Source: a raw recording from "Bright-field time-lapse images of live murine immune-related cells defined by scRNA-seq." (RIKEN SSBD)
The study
Single live mouse cells were filmed in bright field, then isolated by an automated cell picker and profiled by single-cell RNA sequencing, which gave each cell its type. One set covers three cell lines (T cell, leukemia, hematopoietic progenitor); another covers primary blood CD4+ T, CD8+ T and B cells.

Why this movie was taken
It is one of many recordings linking a cell's label-free appearance over time to its sequenced type; it was not chosen for a particular event. The target cell was assigned to the T cell line; the three lines were apparently imaged as a mixture (inferred from the file name), so any other cell in view is of unknown type. Nikon Ti2-E inverted microscope, 20x, one focal plane, greyscale transmitted light; brightness is optical contrast and depends on focus, not a reporter. 30 frames, 1 min apart, 0 to 29 min. The field is 32 x 32 µm, enlarged 4x (0.08 µm per pixel as shown), with fixed contrast and no frames dropped or averaged. The crop appears re-centred on the cell each frame (inferred), so travel across the dish cannot be read. No treatment is recorded; medium, temperature and substrate are unknown.

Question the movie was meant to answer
What do the cell's shape, outline and internal texture look like over half an hour, and do they change?

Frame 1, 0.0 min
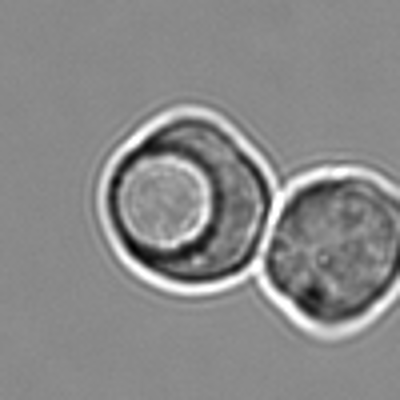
The target is a mouse T-line lymphocyte, later typed by its transcriptome, and it is touching a neighbour of unknown type. Lymphocytes are typically compact cells in which a large nucleus fills most of the volume, wrapped by thin cytoplasm. An actomyosin cortex sets their outline, while endosomes, lysosomes and ion pumps manage internal membrane and water. The recording asks whether shape and internal texture, without labels, stay stable over half an hour.

This cell is not in the textbook state. A smooth, round compartment about 7 µm wide occupies much of its roughly 13 µm body, pressing the remaining cytoplasm, and probably the nucleus, into a crescent on the side facing the neighbour. The compartment's interior matches the medium in tone, and its bright-inside, dark-outside border mirrors the cell's own edge, so it is probably watery fluid of lower refractive index than cytoplasm: a giant vacuole. A swollen endolysosome or fused macropinosomes could produce this, perhaps under stress; an engulfed cell would be expected to show more texture. One focal plane cannot exclude a deep surface pocket.

The plasma membrane looks continuous, without blebs, and the outline is slightly angular. The neighbour is granular throughout, has no comparable vacuole, and meets the target along a short, flattened contact.

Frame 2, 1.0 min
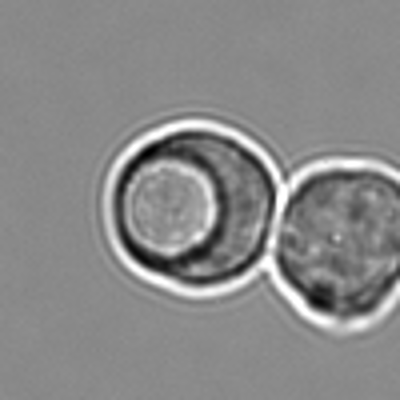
The T-line cell is remodelling its cortex while the large compartment inside it holds steady. Over this minute the corner of the body farthest from the contact's lower edge pulled in by roughly 1 µm and the outline became rounder, though a slight flattening appeared along the side next to the compartment's lower edge. Local shifts in actomyosin tension probably drive this: cortical actin in animal cells typically turns over within a few tens of seconds (PMC6080608), so a minute is ample. A small tilt or roll of the cell could contribute to the new profile.

The compartment stays about 7 µm wide, smooth and nearly circular despite the reshaping around it. That fits a fluid-filled vacuole held round by membrane tension and internal pressure, with no sign of rapid swelling, emptying or fusion, although a surface pocket is still not excluded.

The neighbour also changed its outline slightly, and its granules shifted, so both cells appear mechanically active. Their contact persists.

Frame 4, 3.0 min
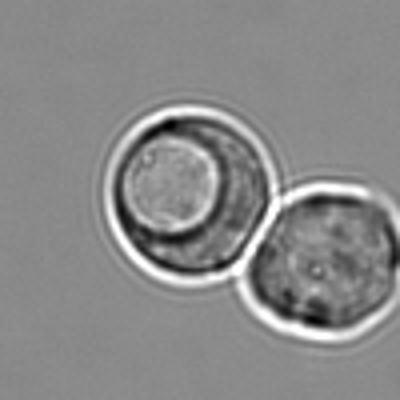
The T-line cell and its neighbour turned together as an attached pair, mostly between 2 and 3 min. Their flattened interface tilted by roughly 15° without opening, and its length stayed near 6 µm. The large compartment moved around the cell in the same sense, keeping roughly opposite the neighbour, so the target mostly rolled with the pair, though some internal shift is possible. Adhesion probably couples the two cells; weak attachment to the dish, medium flow or the neighbour's own cortical activity could supply the turning force.

The target also became rounder: the flattening beside the compartment's lower edge was still faint at 2 min and is now gone, consistent with reversible changes in cortical tension. The compartment holds at about 7 µm and stays circular, again arguing against rapid filling or emptying. A tiny granule now appears near its outer margin; it could be an intraluminal vesicle or a cytoplasmic granule overlapping in projection.

The neighbour reshaped more, replacing its pointed lower end with a broader, angular outline.

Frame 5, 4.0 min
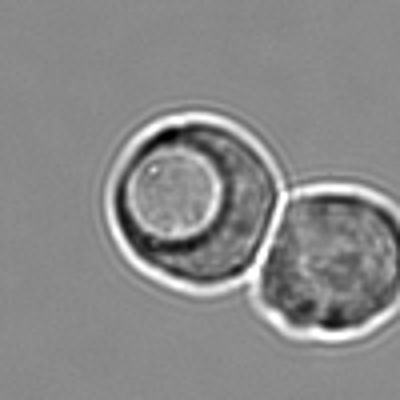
The contact swung partly back while the T-line cell's outline shifted from nearly round to angular. The interface recovered 8 or 9° of its earlier tilt and now looks straighter, perhaps half a micrometre longer. The large compartment and a dark patch in the cytoplasmic crescent moved by only 2 or 3° around the cell, so the target did not roll rigidly with the contact; the neighbour probably pivoted against it, or the target's cortex yielded locally. The target's edge now draws into a corner at the contact's upper end, and its far lower side is flatter. Adhesion pulling against cortical tension could produce this; tilt could contribute.

The compartment stays round and about 7 µm wide, so the reshaping did not need it to change volume. Its granule is sharper, probably a focus effect, yet has barely moved relative to the compartment. A submicrometre particle free in watery fluid would usually diffuse micrometres in a minute, so this granule is probably membrane-bound or in overlying cytoplasm.

The neighbour's lower margin became scalloped and its granules rearranged, suggesting its cortex remains active.

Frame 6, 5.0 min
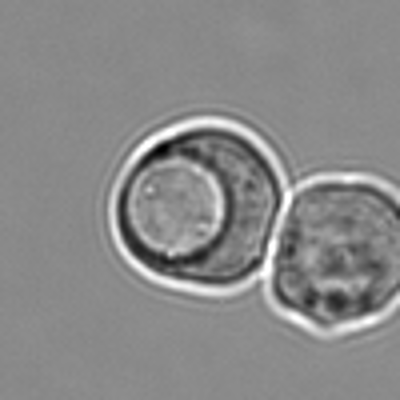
The contents of the T-line cell turned further than its contact with the neighbour, and back toward where they lay before the 3 min swing. The compartment, its granule and the dark cytoplasmic patch at the thin rim all moved around the cell in one sense, by roughly 15 to 20°, while the interface tilted only about 5°, continuing its return. This weakens the earlier picture of an attached pair turning as one rigid body: the target's interior may be rotating inside its cortex, or the whole cell may be rolling against the neighbour while their adhesions slip. Either way, the contact stayed closed and about as long.

The granule kept its distance from the compartment's centre, again fitting a wall-bound or overlying particle. Additional small spots now mark the compartment's inner margin and the crescent, perhaps vesicles brought into focus by a roll out of plane. Any compartment enlargement is only a few percent, too small to separate from focus.

The target's upper contact corner softened, and the neighbour's scalloped lower margin gathered into one blunt point, probably through shifting cortical tension.

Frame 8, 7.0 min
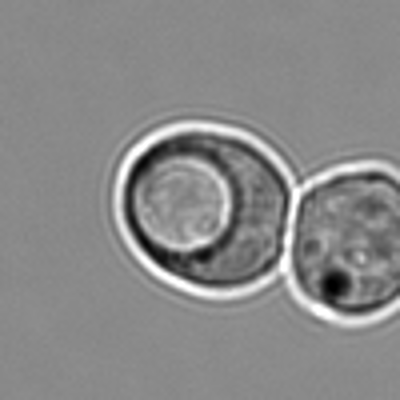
The T-line cell's interior stopped turning, so the rotation inferred at 5 min was not sustained. Between 6 and 7 min the contact instead swung by roughly 10° while the dark spot under the compartment stayed nearly in place. The neighbour probably pivoted against the target, with adhesions slipping or the target's cortex yielding locally. The interface stayed closed and a little over 6 µm long, so adhesion still outweighs whatever moves the cells.

The target became more oval, its sides sloping toward the contact, probably through shifting cortical tension or a pull from the neighbour. Its compartment remains round, within a few percent of its earlier size. The compartment's granule was visible at 6 min and is now lost, more likely out of focus than dissolved.

The neighbour's blunt point rounded away by 7 min. Its row of dark granules gave way to one very dark body about 2 µm wide. Granules could have clustered or fused, but one refractile droplet or granule moving through focus fits equally well.

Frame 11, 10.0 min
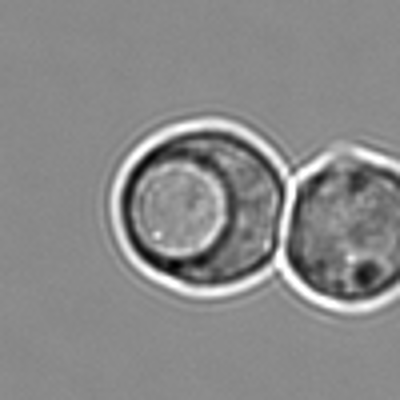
The T-line cell kept reshaping its cortex around a stable compartment. Its outline was briefly uneven at 8 min beside the compartment's lower edge, then rounded up from its earlier oval, probably as cortical tension evened out. The compartment stayed circular and the same size. A bright granule at its outer margin at 10 min, if the earlier one, supports loss of focus at 7 min. The dark rim patch slid about 2 µm outward along the compartment without the compartment following, suggesting local cytoplasmic movement or focus change rather than rigid rolling.

The neighbour's dark body persisted and moved 2 to 3 µm away from the contact, passing a bright spot. This favours a lasting, mobile organelle or droplet over a transient granule cluster. Between 9 and 10 min the neighbour raised a pointed corner, probably a cortical protrusion; its faint tip may lie out of focus, so rupture need not be invoked. Contact length held, and its few-degree swings left no clear net turn.

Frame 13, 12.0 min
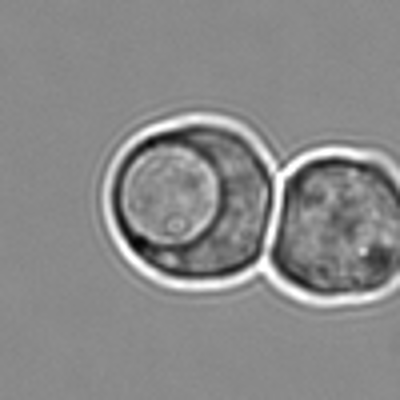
The T-line cell's interior is shifting, but not as a rigid unit. The compartment slid about half a micrometre toward the upper rim, widening the cytoplasm below it, and the dark rim patch moved another 2 µm or so outward in the same rotational sense. The compartment's granule, if still the same one, travelled about 2 µm the opposite way, mostly between 11 and 12 min, and now appears as a small ring, either a vesicle or a defocused granule. That weakens my earlier inference of a fixed, wall-bound particle; it could slide along the membrane or ride in overlying cytoplasm. The compartment measures about 5% wider, still within focus uncertainty.

The cortex turned angular at 11 min, then relaxed along the lower side while flattening beside the compartment's upper edge, probably through shifting tension. The neighbour retracted its pointed corner by 11 min, supporting a transient protrusion over rupture. Its dark body lies farther from the contact and blurred by 12 min. The contact stays closed and has lengthened by roughly 0.8 µm over these two minutes while swinging several degrees upright and back, so the two cells are probably spreading onto each other.

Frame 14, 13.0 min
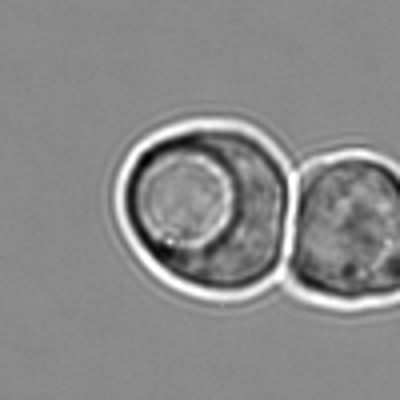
The T-line cell and its neighbour keep spreading onto each other: their contact lengthened by another half a micrometre or so while staying closed and changing tilt by only a few degrees. Adhesion may be gaining over cortical tension at the contact edges, but so short an interval cannot separate stronger bonding from tilt. The target's cortex also flattened along the lower side next to the compartment, which, with the sloping opposite side, made the cell obliquely oval again.

The compartment's width did not grow further, weakening any case for swelling at 12 min. Its border now has a stronger bright inner ring, pointing to a focal shift. The small ring inside it is gone, and a sharp bright granule sits at the margin beside the dark rim patch. It could be the same granule, now in focus and about 2 µm away, or the bright cytoplasmic spot previously below the compartment. The dark patch stopped sliding outward.

The neighbour smoothed its upper edge, and its dark body kept its distance from the contact.

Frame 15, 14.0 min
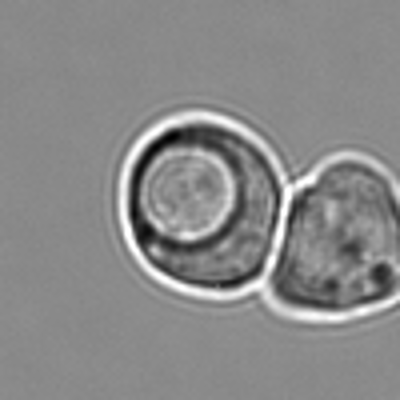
The T-line cell's interior turned again, further than its contact with the neighbour. The compartment shifted around the cell by roughly 15° and the dark rim patch slid about 2 µm in the same sense, while the interface swung only 7 or 8°. As at 5 min, this fits rolling against slipping adhesions or movement beneath the cortex. Because the patch outran the compartment, rigid rolling alone is unlikely.

The compartment kept its size and round form as the target's oval outline rounded up. A bright spot now lies in the cytoplasm just outside it; if this is the granule seen at 13 min, it is cytoplasmic rather than inside the vacuole.

The contact stayed closed and roughly as long, so the recent lengthening largely held. Beside its upper end the neighbour's free edge kinked into a step below a domed top, and its body tapered upward, probably through uneven cortical contraction or a small bulge. The neighbour's dark body is sharply round again, favouring a focus change over dispersal.

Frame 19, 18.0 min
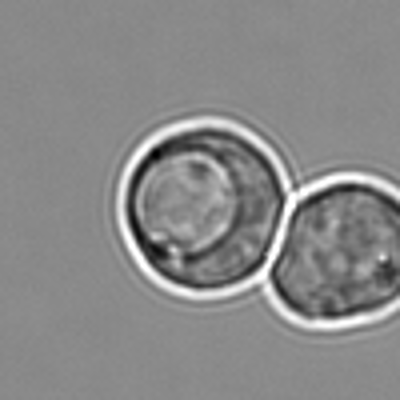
The T-line cell and its neighbour are both rounding up, probably because cortical tension is regaining ground against adhesion. The target became oblique and angular at 15 min, then relaxed to nearly circular by 18 min. The neighbour's dome and step disappeared by 15 to 16 min, so that bulge was transient. Their contact stayed closed but shortened by about 1 µm between 15 and 17 min; the spreading I said had largely held at 14 min was therefore reversible.

The compartment changed its optics at 16 min, losing much of its bright inner ring, blurring along the side facing the contact, and measuring roughly 5% wider through 18 min. Slight swelling is possible, but the weaker border favours a focal shift or tilt. A small ring seen over the compartment from 15 min moved toward its lower outer margin, while a dark spot settled near the opposite upper side. Such separate movements suggest vesicles or cytoplasm carried along the vacuole's surface, although intraluminal bodies remain possible.

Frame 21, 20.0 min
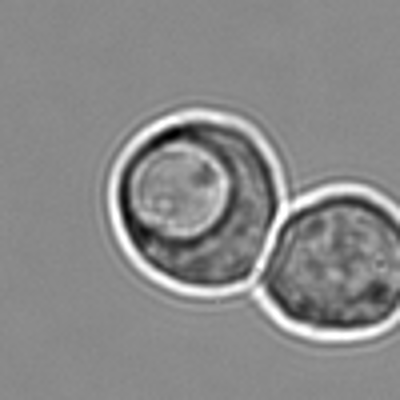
The T-line cell's interior turned again, further than its contact with the neighbour. The compartment moved around the cell by nearly 20°, spread over both minutes, and the dark rim patches on both sides of it followed in the same sense by roughly 10 to 25°, almost entirely between 19 and 20 min. The interface tipped about 6° the other way at 19 min and then swung about 9° in the shared sense. The structures ended up turned in one direction and by comparable amounts, so rolling of the whole cell against slipping adhesions fits better than at 14 min, although their different timing keeps rotation or flow beneath the cortex possible.

The compartment's bright ring strengthened and its width fell back by a few percent, arguing against the swelling considered at 18 min. Its dark spot followed the turn, but the small ring moved inward from the margin, so not all of these particles share one attachment.

The target's rounding did not last: its side slopes toward the contact again, probably under uneven cortical tension. The neighbour, angular at 19 min, became rounder by 20 min. A faint band inside its contact edge suggests the still-closed interface has tilted out of plane.

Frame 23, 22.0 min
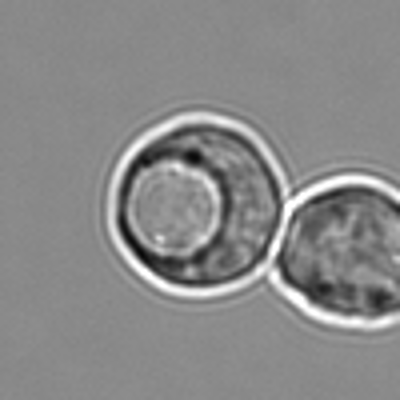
The T-line cell's interior reversed its turn and is now swinging the other way, through a wider arc than the one it made up to 20 min. The compartment moved about 1.5 µm around the cell in two steps, roughly 40° in total, and wider cytoplasm opened above it. The contact kept its tilt to within about 4° until 21 min, then swung some 8° in the same sense as the compartment. Rolling against slipping adhesions or rotation beneath the cortex could both explain the mismatch.

The dark spot seen over the compartment at 20 min reached its margin at 21 min and now appears outside it. If it is one particle, it was probably cytoplasm or a vesicle overlying the vacuole, which weakens the intraluminal reading. The compartment stays circular, with its width unchanged within focus error.

The contact also shortened by about 1 µm over the two minutes without opening, probably because cortical tension again pulled its edges in, although tilt could contribute. The target's free edge became nearly circular again. The neighbour's lower side sloped more, with two dark bodies now near that margin.

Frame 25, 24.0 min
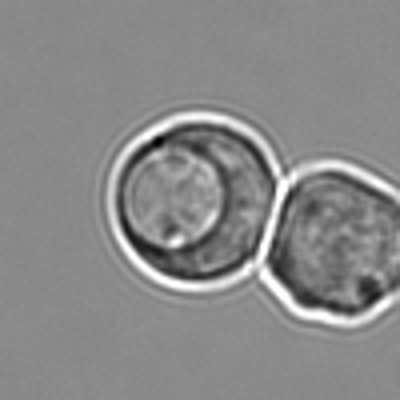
The T-line cell and its neighbour re-spread onto each other, undoing the shortening seen at 22 min. Their contact lengthened by roughly 1 to 1.5 µm over both minutes and straightened at nearly constant tilt. Adhesion probably regained ground over cortical tension, although the neighbour's shape change could also have pressed the surfaces together: it was smoothly rounded at 23 min, then flat-sided with a scalloped lower margin at 24 min. The contact seems to fluctuate rather than mature steadily.

The target's interior reversed its turn once more. The compartment moved back by about 15°, narrowing the cytoplasm above it, and the dark rim patch shifted nearly 2 µm in the same sense. With the swings up to 20 and 22 min, this makes a back-and-forth motion rather than steady rotation. A bright granule at the lower margin moved 1 to 2 µm the opposite way and gained a dark partner, so rigid rolling alone cannot explain this. The compartment's slight widening comes with a weaker bright ring, again favouring focus over swelling.

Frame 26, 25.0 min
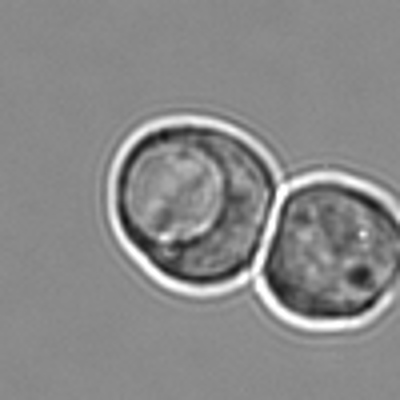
The neighbour rounds up while keeping its wider contact with the T-line cell. Its scalloped lower margin and flat upper side became smooth arcs, and its far end drew in toward the contact, probably as cortical tension evened out. The interface held its length and tilt within about half a micrometre and a degree or so. That weakens my suggestion at 24 min that the neighbour's flattened shape pressed the surfaces together; adhesion holding the wider contact fits better.

The neighbour's dark body sharpened and moved about 1 µm inward from the margin, and a compact bright spot appeared, consistent with rearrangement, a focal shift or both.

The target went the other way, becoming obliquely oval as its lower outer side flattened beside the compartment. Its interior kept turning beneath the steady contact: the compartment moved another half a micrometre or so, roughly 15°, toward the upper rim at the same size, and the bright granule and dark rim patch slid nearly 1 µm in the same sense. Movement beneath the cortex, or the flattening side pushing the contents round, could explain this. A small ring now lies in the cytoplasm just outside the compartment, probably a vesicle moved or brought into focus.

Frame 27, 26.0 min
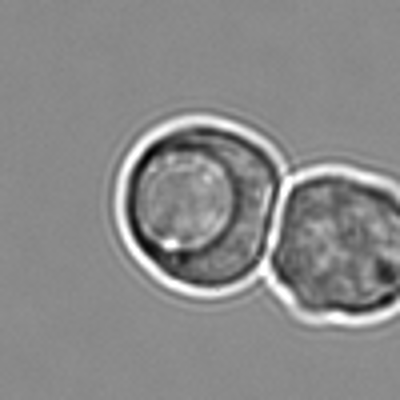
The neighbour has undone its rounding within a minute, so the cortical evening-out I inferred at 25 min was temporary. Its lower margin became scalloped again, the side beside the contact's lower end drew in, and its upper edge turned slightly wavy, probably through uneven actomyosin tension. The dark body moved roughly 1.5 µm away from the contact and the compact bright spot disappeared, so movement, refocusing or both remain possible.

The T-line cell instead relaxed from oblique to nearly round. Its contact kept its length and stayed closed, tilting only a few degrees; adhesion therefore held through opposite shape changes in the two cells.

The compartment shifted slightly around the target, widening the cytoplasm above it, but remained circular and the same width. Its granule at the lower margin stayed close to the same site and became much brighter, while the nearby ring gave way to a dark spot. Those appearances probably reflect refocused vesicles or granules, not new contents. The irregular patches over the compartment also cleared, favouring overlying or out-of-focus material.

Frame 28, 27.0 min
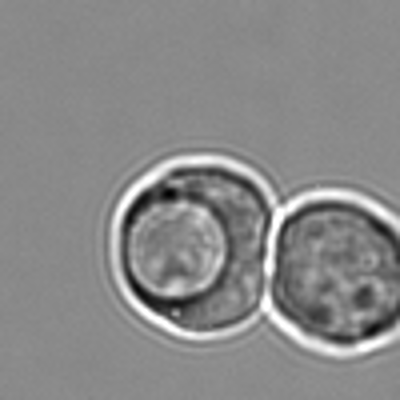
The neighbour's cortex has smoothed again within a minute: its scalloped lower margin and wavy upper edge are now continuous arcs. Alternating scalloped and rounded phases since 24 min suggest fluctuating actomyosin tension rather than progress toward either shape.

The T-line cell did the opposite, growing angular as its edge flattened beside both the upper and lower sides of the compartment. The contact stayed closed and about as long, so adhesion again held through opposite shape changes. It turned about 7°, while the compartment moved around the cell by roughly 15° in the same sense, widening the cytoplasm above it. The earlier back-and-forth turning continues, by rolling against slipping adhesions or by movement beneath the cortex.

The compartment remains circular and unchanged in width. Its bright granule faded to a diffuse patch, and the dark spot just outside gave way to a tiny bright one, probably the same particles passing through focus. A compact dark body about 1 µm wide now stands out in the cytoplasm above the compartment, much like the one at 22 min, probably a dense granule or droplet moved into focus. The neighbour's dark body, now sharply round, lies over 1 µm nearer the contact.

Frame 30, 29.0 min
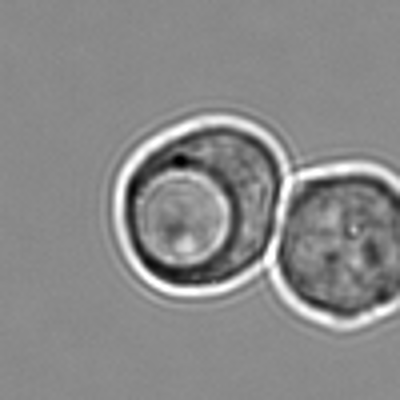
The T-line cell and its neighbour gave back part of their contact: it shortened by about 1 µm between 27 and 28 min, then held, closed. Cortical tension probably pulled in the contact edges again. The compartment moved another 20° or so around the target, mostly in that first minute, while the interface swung about 5° the opposite way. That favours slipping adhesions or movement beneath the cortex over the pair turning together. Over the compartment, a dark and a bright spot moved inward together by over 1 µm and partly back, so they may be one refractile vesicle.

The target turned obliquely oval, and its lower corner, present at 28 min, rounded off. The neighbour regained a flat upper edge and blunt lower point, consistent with fluctuating tension.

Across the recording, both cells kept intact outlines while reshaping every minute or so. The compartment stayed circular and within several percent of its starting width, supporting a long-lived fluid vacuole, although its origin and a deep surface pocket remain unresolved.

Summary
This T-line lymphocyte combines an active cortex with a remarkably stable internal compartment. From 0 to 29 min, a smooth, round compartment about 7 µm wide pressed the cytoplasm, and probably the nucleus, into a crescent. It is probably a giant fluid vacuole held round by membrane tension and internal pressure, though a deep surface pocket is not excluded.

Around it the cell changed between angular, oval and nearly round within minutes, probably through shifting actomyosin tension. In suspended fibroblasts, myosin II drives shape fluctuations of this general kind, though faster ones (PMC4275901). Three cells of the same line filmed without a neighbour also reshape from minute to minute, so the contact is not needed for it. The neighbour, of unknown type, also reshaped: it raised and withdrew a corner (9 to 11 min), formed a temporary dome (14 min) and alternated between scalloped and smooth margins (24 to 27 min).

The contact never opened, but lengthened from 10 to 13 and 22 to 24 min and shortened at 15 to 17, 20 to 22 and 27 to 28 min, probably as adhesion competed with cortical tension. The compartment swung back and forth, often further than the contact, by rolling against slipping adhesions or movement beneath the cortex.

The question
The movie answers this partly. The outline is continuous, with no obvious blebs, and changes repeatedly: angular at 0 min, oblique at 7 and 15 min, nearly circular at 3, 18 and 22 to 24 min, and obliquely oval at 29 min. The dominant internal feature persists: a large, smooth compartment beside a textured cytoplasmic crescent, with width varying only several percent, within focus uncertainty. Small granules and dark patches move, appear and disappear, but one focal plane cannot separate real movement from refocusing or rolling. Volume, nuclear position and the compartment's identity therefore remain unresolved. One cell touching a neighbour also cannot show what is typical of this T-cell line; none of those three other cells shows such a large, clear compartment.

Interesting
1. The compartment occupies about 15% of the cell's volume if both are spheres. It could be a swollen endolysosome or fused macropinosomes, perhaps reflecting stress. In macrophages, fresh macropinosomes shrink to about a fifth of their volume within ten minutes (PMC9203271), so one that holds its size for half an hour would have to be stalled, while osmotically swollen late endosomes and lysosomes form large, mostly empty vacuoles in other cell lines when their lipid signalling is blocked (PMC10803372). Persistence is certain; a fluid vacuole is likely, provided its border and the cell's edge lie on the same side of focus, because edge contrast flips with focus; its origin is unknown. Z-stacks with membrane dye, extracellular dextran and LAMP1 labelling would distinguish a vacuole from a pocket and test its origin; the cell's transcriptome could be checked for lysosomal or stress programmes.

2. The compartment turns relative to the contact, clearly at 5, 20 to 22 and 27 to 28 min, and repeatedly reverses: out and back between 2 and 5 min, one way up to 20 min, about 40° the other way by 22 min, and back again by 25 min. This could mean rolling on slipping adhesions or rotation beneath the cortex. The mismatch is fairly secure, the mechanism is not. Three-dimensional imaging of surface beads, nucleus and vacuole, with actomyosin or microtubule inhibitors, would separate them.

3. The contact fluctuates by 1 to 1.5 µm at a time yet stays closed, suggesting reversible adhesion rather than steady maturation. Persistence is secure; the cause is tentative, since tilt contributes. Typing the neighbour, imaging LFA-1 and F-actin, and blocking integrins would test it.

